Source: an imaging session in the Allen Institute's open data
# VIP interneurons in visual cortex burst in local groups

VIP interneurons are often described as the receivers of a broadcast. The animal runs, is surprised or is rewarded, and these cells announce it across the cortex. In this mouse, their largest signals during an hour-long visual task were mostly local. In one second-long episode, 83% of the VIP cells recorded in primary visual cortex became active while most of those in the neighbouring visual area stayed quiet. About a minute later the neighbouring area erupted and primary cortex barely moved. A cell's neighbours predicted its activity about six times better than the pictures and the mouse's measured behaviour combined.

The cells also did what VIP cells are known to do in this task: they grew active between pictures, and more so when a picture failed to appear. But that signal was patchy and erratic, and in one area it depended strongly on which picture had just been shown. On a blank screen, even running, their best-known driver, could begin with a lull in their activity.

## The circuit and the experiment

VIP cells are inhibitory neurons named after the vasoactive intestinal peptide they make. Other work has established that they are concentrated in the upper cortical layers and mainly inhibit somatostatin interneurons, which in turn inhibit the dendrites of excitatory pyramidal cells. Active VIP cells therefore tend to release pyramidal cells from inhibition. Somatostatin cells inhibit VIP cells in return, so the two populations compete. VIP axons run mostly vertically, and the disinhibition they produce is local (Karnani and colleagues, 2016; reviewed in PMC8867699). Where VIP cells fire together should thus determine where the cortex is disinhibited.

This Allen Institute session followed 86 VIP cells in one six-month-old male mouse for 75 minutes. Thirty lay in primary visual cortex (V1), at depths of 75 and 158 µm. Fifty-six lay in the lateromedial area (LM), a higher visual area next to V1, at 71, 144, 225 and 276 µm. Each field was about 400 µm wide and was imaged nine times a second. The cells carried the calcium indicator GCaMP6f, and their activity is given as ΔF/F, the percentage rise in fluorescence above baseline.

For an hour, a natural picture flashed for a quarter of a second, with half a second of grey between flashes. The mouse earned water by licking when the picture changed. It knew the eight pictures from 51 earlier sessions. On 187 occasions a flash was omitted. Five minutes of grey screen preceded and followed the task, and a film ended the session.

The mouse caught 62% of changes in the first 35 minutes and only 5% in the last 25. It was an avid runner, moving for 80% of the task at a median 37 cm/s.

## Bursts usually favour one area

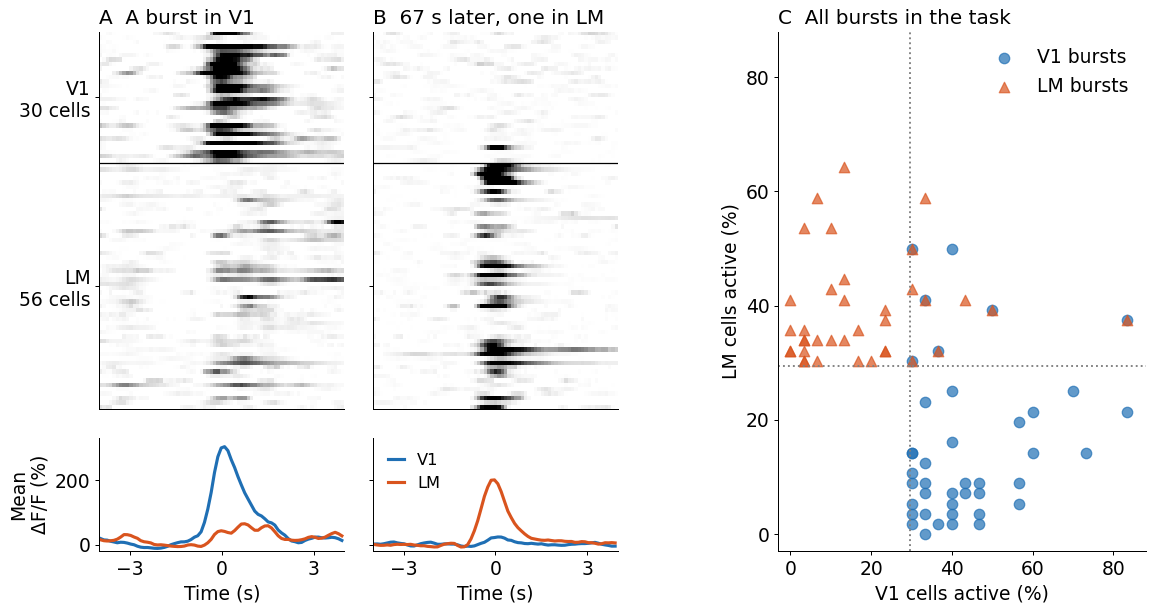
*A, B: two of the largest bursts. Each row is a cell, and darker means more active. C: the share of each area's cells recruited by every burst in the task. Dotted lines mark the burst threshold.*

Call it a burst when at least 30% of an area's VIP cells are simultaneously far above their usual level, by 2.5 standard deviations or more. V1 produced 41 bursts during the task and LM produced 37. A typical burst lasted one second and lifted the area's mean signal to 71% ΔF/F in V1 or 97% in LM. Independent cells would not do this: with each cell's activity shifted in time, no more than 23% were ever active together.

Only 7 of the V1 bursts and 9 of the LM bursts were matched by a burst in the other area, whereas two random halves of the LM population matched about 60% of the time. The areas did share some drive. Chance would match only 2–3% of bursts, and during a typical burst the other area rose to about 28% ΔF/F, from its usual 3–4%. But in four bursts out of five, only one area reached the threshold.

Bursts crossed depth much more readily than they crossed between areas. When the shallowest V1 cells burst, a median 45% of the V1 cells about 80 µm beneath them joined in, against 6% of LM cells at a similar depth. When the shallowest LM cells burst, 44% of the LM cells beneath them joined, against 18% of the corresponding V1 cells.

Bursts arose at ordinary running speeds, mostly without eye movements and with no evident jolt of the brain. Cell bodies brightened by 58% in V1 and 93% in LM, while the surrounding tissue brightened by only 7% and 15%, so background glow cannot account for them. The pupil was 1–3% wider than usual, leaving room for a contribution from arousal. The clearest trigger was a missing picture. The extended gaps at omissions filled 6.5% of the task but held 21 of the 37 LM bursts and 11 of the 41 V1 bursts. Most V1 bursts had no trigger that could be identified.

A plausible mechanism is local positive feedback. VIP cells are known to be electrically coupled, and some release acetylcholine onto one another (PMC8867699). By suppressing somatostatin cells they also remove their own brake. A small push could thus ignite a neighbourhood. This is a guess, since a strong input aimed at one patch of cortex would look the same.

The same cells could also act in unison. When the film began, up to 77% of V1 cells and 61% of LM cells became active, and both areas averaged about 100% ΔF/F for ten seconds. No ten seconds of the task came close. Both areas were also strongly active as the recording opened.

## Shared activity fades over a few hundred micrometres

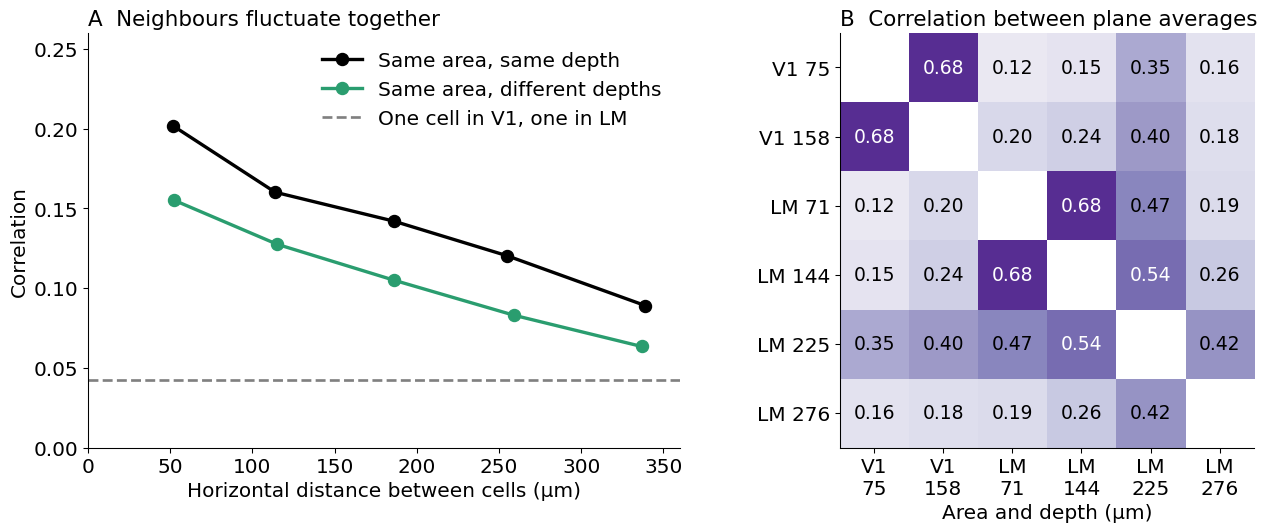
*Correlations during the task, after removing what stimuli and measured behaviour predict. A: pairs of cells. B: averages of whole imaging planes.*

Other VIP cells in the same area predicted 18% of the median cell's variance in held-out stretches of the task, or 11% using only those at other depths. Cells in the other area predicted 2%. Pictures, omissions, licks, rewards, running, pupil, gaze and brain motion together predicted 3%. Measurement noise holds all these figures down, but the 28 cleanest cells showed the same contrast, at about 37% for the same area, 3% for the other and 7% for stimuli and behaviour.

Within an area, proximity mattered. With the predictable effects of stimuli and behaviour removed, cells 20–75 µm apart had a mean correlation of 0.17. Beyond 300 µm it was 0.07, approaching the 0.04 of pairs split between V1 and LM. The decline was similar for cells in different planes, from 0.16 to 0.06, so it does not come from light spilling between neighbours. It survived the removal of possible duplicate cells and of the bursts themselves. It was also present on the grey screen after the task (0.13 to 0.06), so it needs no pictures, although on the grey screen before the task only LM showed it. During the film, activity was more widely shared and the gradient was shallower.

The two upper planes of each area rose and fell together, with a correlation of 0.68 in both V1 and LM. Planes at matching depths in different areas reached only 0.12 and 0.24. Still, the groups were not strict columns. In LM, 100 µm of vertical separation cost a pair at least as much correlation as 100 µm of horizontal separation, roughly 0.03–0.04.

The division between areas had an exception. The LM cells at 225 µm followed V1 fairly well (0.35–0.40), and LM cells were progressively better coupled to V1 towards one edge of their field (rank correlation with position, 0.62). One guess is that this edge viewed the same part of the screen as the V1 field. Receptive fields were not mapped, so the separation between V1 and LM could reflect distance in the cortex or in visual space as much as an area boundary.

## The smooth omission response is an average of uneven events

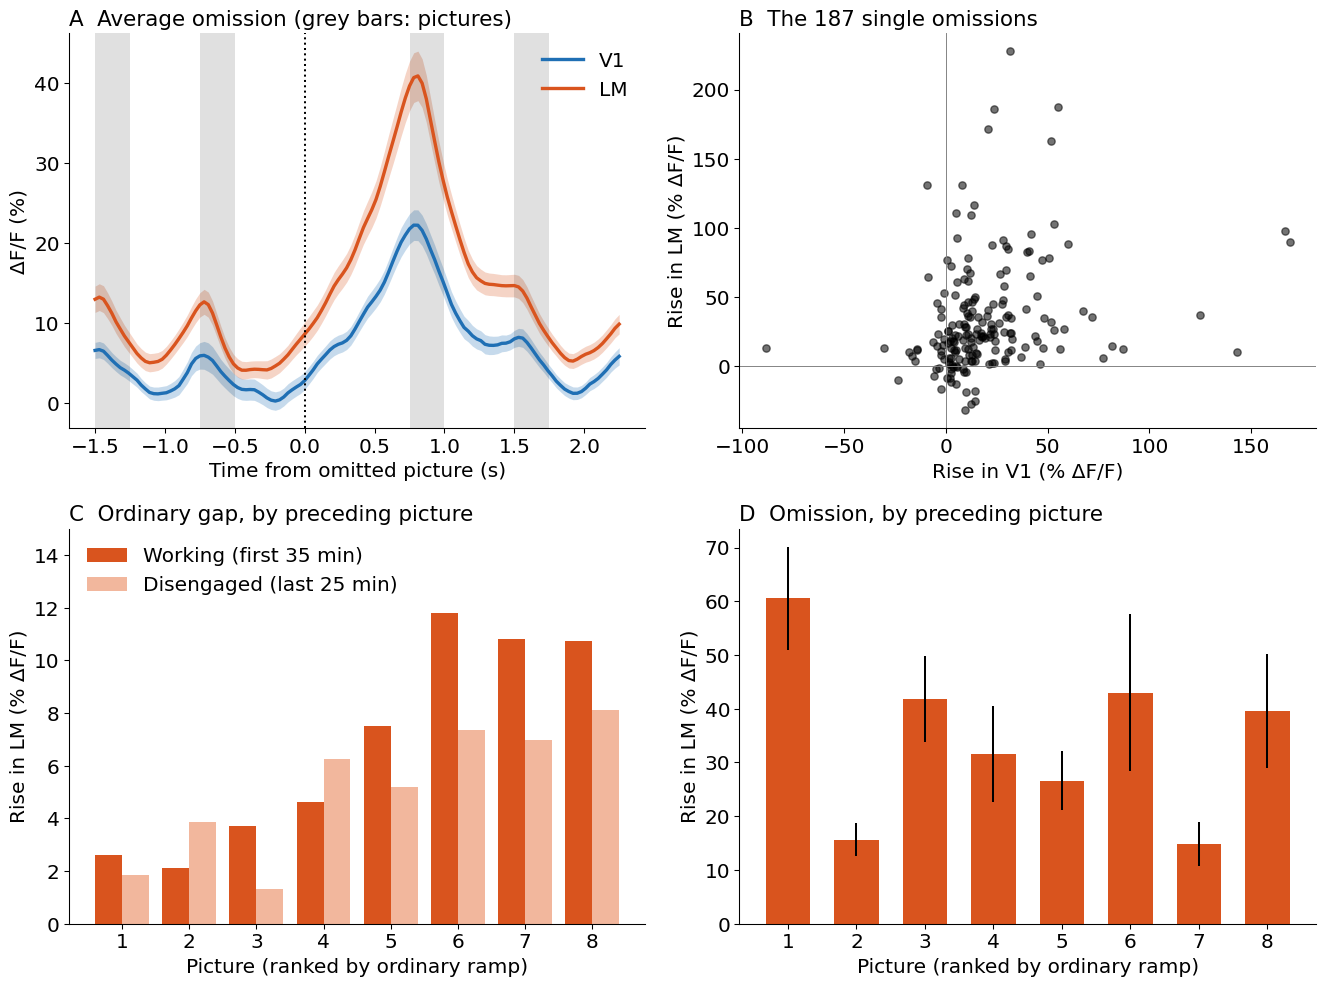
*A: the mean response around an omission. B: its size on single occasions. C, D: the LM rise after each of the eight pictures, in the same order in both panels. Bands and error bars are standard errors.*

Seventy-two of the 86 cells ramped up during the ordinary grey gap, by an average of 3% ΔF/F across V1 and 6% across LM. Their signal peaked about 40 ms after the next picture appeared and then fell. When that picture was omitted, 68 cells climbed significantly further. The mean rise reached 19% in V1 and 33% in LM before the returning picture cut it off. This is the established behaviour of VIP cells with familiar pictures (Garrett and colleagues, 2020, PMC7043888).

Single omissions looked quite different from the average. The largest fifth supplied about 60% of the summed response in each area. A typical responsive cell clearly exceeded its ordinary range on only 17% of omissions, where chance would give 5%, although noise must hide some small responses.

Response size was only loosely shared between V1 and LM, with a rank correlation of 0.34, compared with 0.52 between the two V1 planes and 0.68 between the two upper LM planes. Close neighbours varied together from one omission to the next (0.28) more than distant cells of the same area did (0.10).

The ramp did not need the mouse to be working. During running, the ordinary LM ramp was 6.9% while the mouse performed and 6.8% after it had largely given up. Omission responses persisted too.

A single cell would make an unreliable alarm for a missing event, but the population did much better. A weighted combination of all 86 cells picked out about 70% of omissions while mistaking 5% of ordinary flashes for one. That signal need not be a response to surprise. It also fits a circuit that each picture suppresses and that then recovers, with longer gaps giving local groups more chance to ignite. Spike recordings in the same task support a continuous recovery: visual cortical firing ramps through an omission without a break at the moment the picture was due (PMC12094227).

## In LM, the ramp depends on the picture just seen

The grey gap was physically the same after every picture, but the cells treated it differently. In 54 cells, 39 of them in LM, the ramp depended on the preceding picture. Across the LM population it ranged from 2.4% to 10.1% ΔF/F, about fourfold, or threefold when periods of licking were left out.

The ranking of pictures in LM was similar in the two halves of the task (correlation 0.90), although rewards had become rare in the second half. It also held when only running periods were compared. After a change that the mouse ignored, the very first gap already tended to follow the new picture. V1 was less orderly, and its population ranking did not repeat between halves.

The LM omission response also depended on the picture, ranging from 15% to 60% (p = 0.003). Unexpectedly, it was not an enlarged copy of the ordinary ramp. Three pictures with similarly small ordinary ramps gave omission responses of about 60%, 15% and 40%, and across all eight the two measures showed no clear relation (correlation −0.22).

Earlier work across mice found that VIP omission activity carried no information about the preceding picture (summarised in PMC11787536). This LM patch may be an exception, though the evidence is modest. Each picture contributed only 15–32 omissions, the ranking repeated only moderately between halves (0.57, not significant), and V1 showed no significant effect.

No prediction of the coming picture is needed to explain this. VIP cells in V1 are known to favour weak contrast and to be suppressed by strong contrast, roughly the opposite of somatostatin cells (Millman and colleagues, 2020, PMC7591255). Each picture may leave a different depth and duration of suppression in the patch that views it. That account remains untested here. A simple rebound from suppression fits poorly, because the picture that held LM activity lowest gave one of the smallest omission responses.

## A sprint can begin with a lull

On average, running had its expected effect. Forty-three cells were significantly more active during running in the task, and none was significantly less active. Mean activity rose from 2.2% to 5.4% in V1 and from 4.7% to 9.6% in LM. Running also enlarged the ordinary ramp, from 1.8% to 3.7% in V1 and from 2.6% to 6.8% in LM. Omissions nevertheless drove the cells in a stationary mouse, by 27% in V1 and 23% in LM. And the cells were poor speedometers: the median cell's moment-to-moment correlation with speed was 0.01.

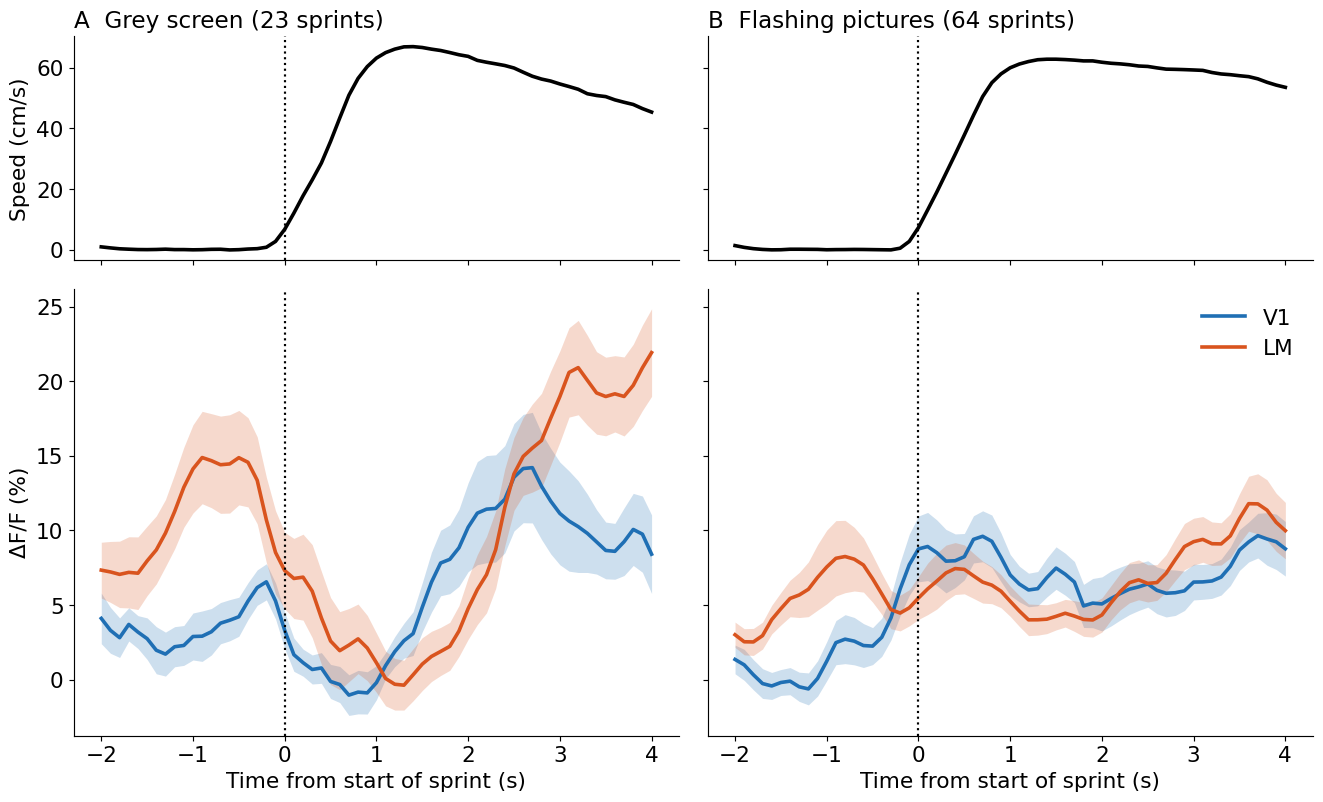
*Speed and VIP activity around the start of sprints lasting at least four seconds, on the grey screen after the task (A) and late in the task (B). Bands are standard errors.*

In the last 25 minutes of the recording the mouse fell into a regular routine. It made 118 sprints, typically lasting six seconds, peaking at 67 cm/s and separated by four-second rests.

On the grey screen, LM cells fell almost to baseline as the mouse accelerated. Their activity was 13% just before the start and 1% about a second into the sprint, even though the pupil had widened by 9%. It reached 20% after three to four seconds, when the mouse was already slowing. The late phase exceeded the early phase in 21 of 23 sprints. V1 cells also waited, rising from 1% to 10% between the same two phases.

The LM dip appeared in uncorrected fluorescence and in the calcium events used to estimate firing. The brain did shift sideways by 1–2 µm at the start, but it stayed shifted while activity recovered, which argues against a simple movement artefact, although movement in depth was not measured. About three-quarters of these sprints began with an eye movement, but the dip did not scale with its size.

Only the grey-screen sprints showed a clear dip. During flashing pictures late in the task, V1 cells rose promptly at the start of a sprint, from 1% to 8%, while LM cells hardly changed. In 32 slower runs earlier in the task, most of them following a pause to lick, LM cells rose promptly too, from 4% to 9%. During the film there was no dip.

Running is known to excite VIP cells through acetylcholine from the basal forebrain (Fu and colleagues, 2014; reviewed in PMC8867699). That drive alone would not produce a two-second lull. Perhaps the launch of a sprint also recruits a transient inhibition, whose strength depends on visual input. Because the grey-screen sprints all came from one five-minute period, the screen cannot be separated from the mouse's state at the time, and this finding especially needs repeating.

## Before a lick, the picture explains about half of the difference

While the mouse was working, LM cells were more active before changes it caught than before changes it missed. Their last three ramps peaked at 16% before 85 hits and 9% before 52 misses (p = 0.001). V1 cells showed no such difference. LM activity was also slightly raised before mistaken licks to an unchanged picture, at 13% against 11%.

It is tempting to read this as attention. However, the mouse caught 77% of changes that followed the four pictures with strong LM ramps, and 49% of those that followed the other four. That advantage held for a given new picture. Among trials with the same preceding picture, the neural difference between hits and misses roughly halved and became statistically marginal. Calcium events in the final gap did not reliably distinguish hits from misses.

A strong ramp might help detection by disinhibiting LM just as the next picture arrives. Equally, some pictures may be easy to detect a change from and happen to produce strong ramps. Eight pictures cannot separate these possibilities.

After a hit, activity fell significantly in 46 cells and rose in 3, and the LM mean dropped from 13% to 2%. Thirty-six cells also fell after unrewarded licks. The mouse usually braked as it licked, and braking without licking also lowered LM activity, from 14% to 5%, so the loss of running drive is the likeliest cause. Activity lingered for the first second on hits, which could reflect either the new picture or the water. There was nothing like the widespread activation by reward reported in VIP cells during initial learning of an auditory task (Szadai and colleagues, 2022, PMC9683790), perhaps because this mouse had long since learned to expect its reward.

## What this suggests about the circuit

In this one mouse, signals available to the whole visual cortex, such as running or a gap in the stimulus, raised VIP activity on average, and the start of a film drove both areas at once. During the familiar task, however, such signals left largely undetermined which cells would fire on a given occasion. That was better predicted by the cells within a few hundred micrometres.

Neither somatostatin nor pyramidal cells were recorded, so the consequences must be inferred from other work. If VIP cells disinhibit their surroundings as expected, the strongest release from inhibition during the task came in patches. Each recorded patch had such an episode about once every minute and a half, for about a second, usually while the other was far less affected.

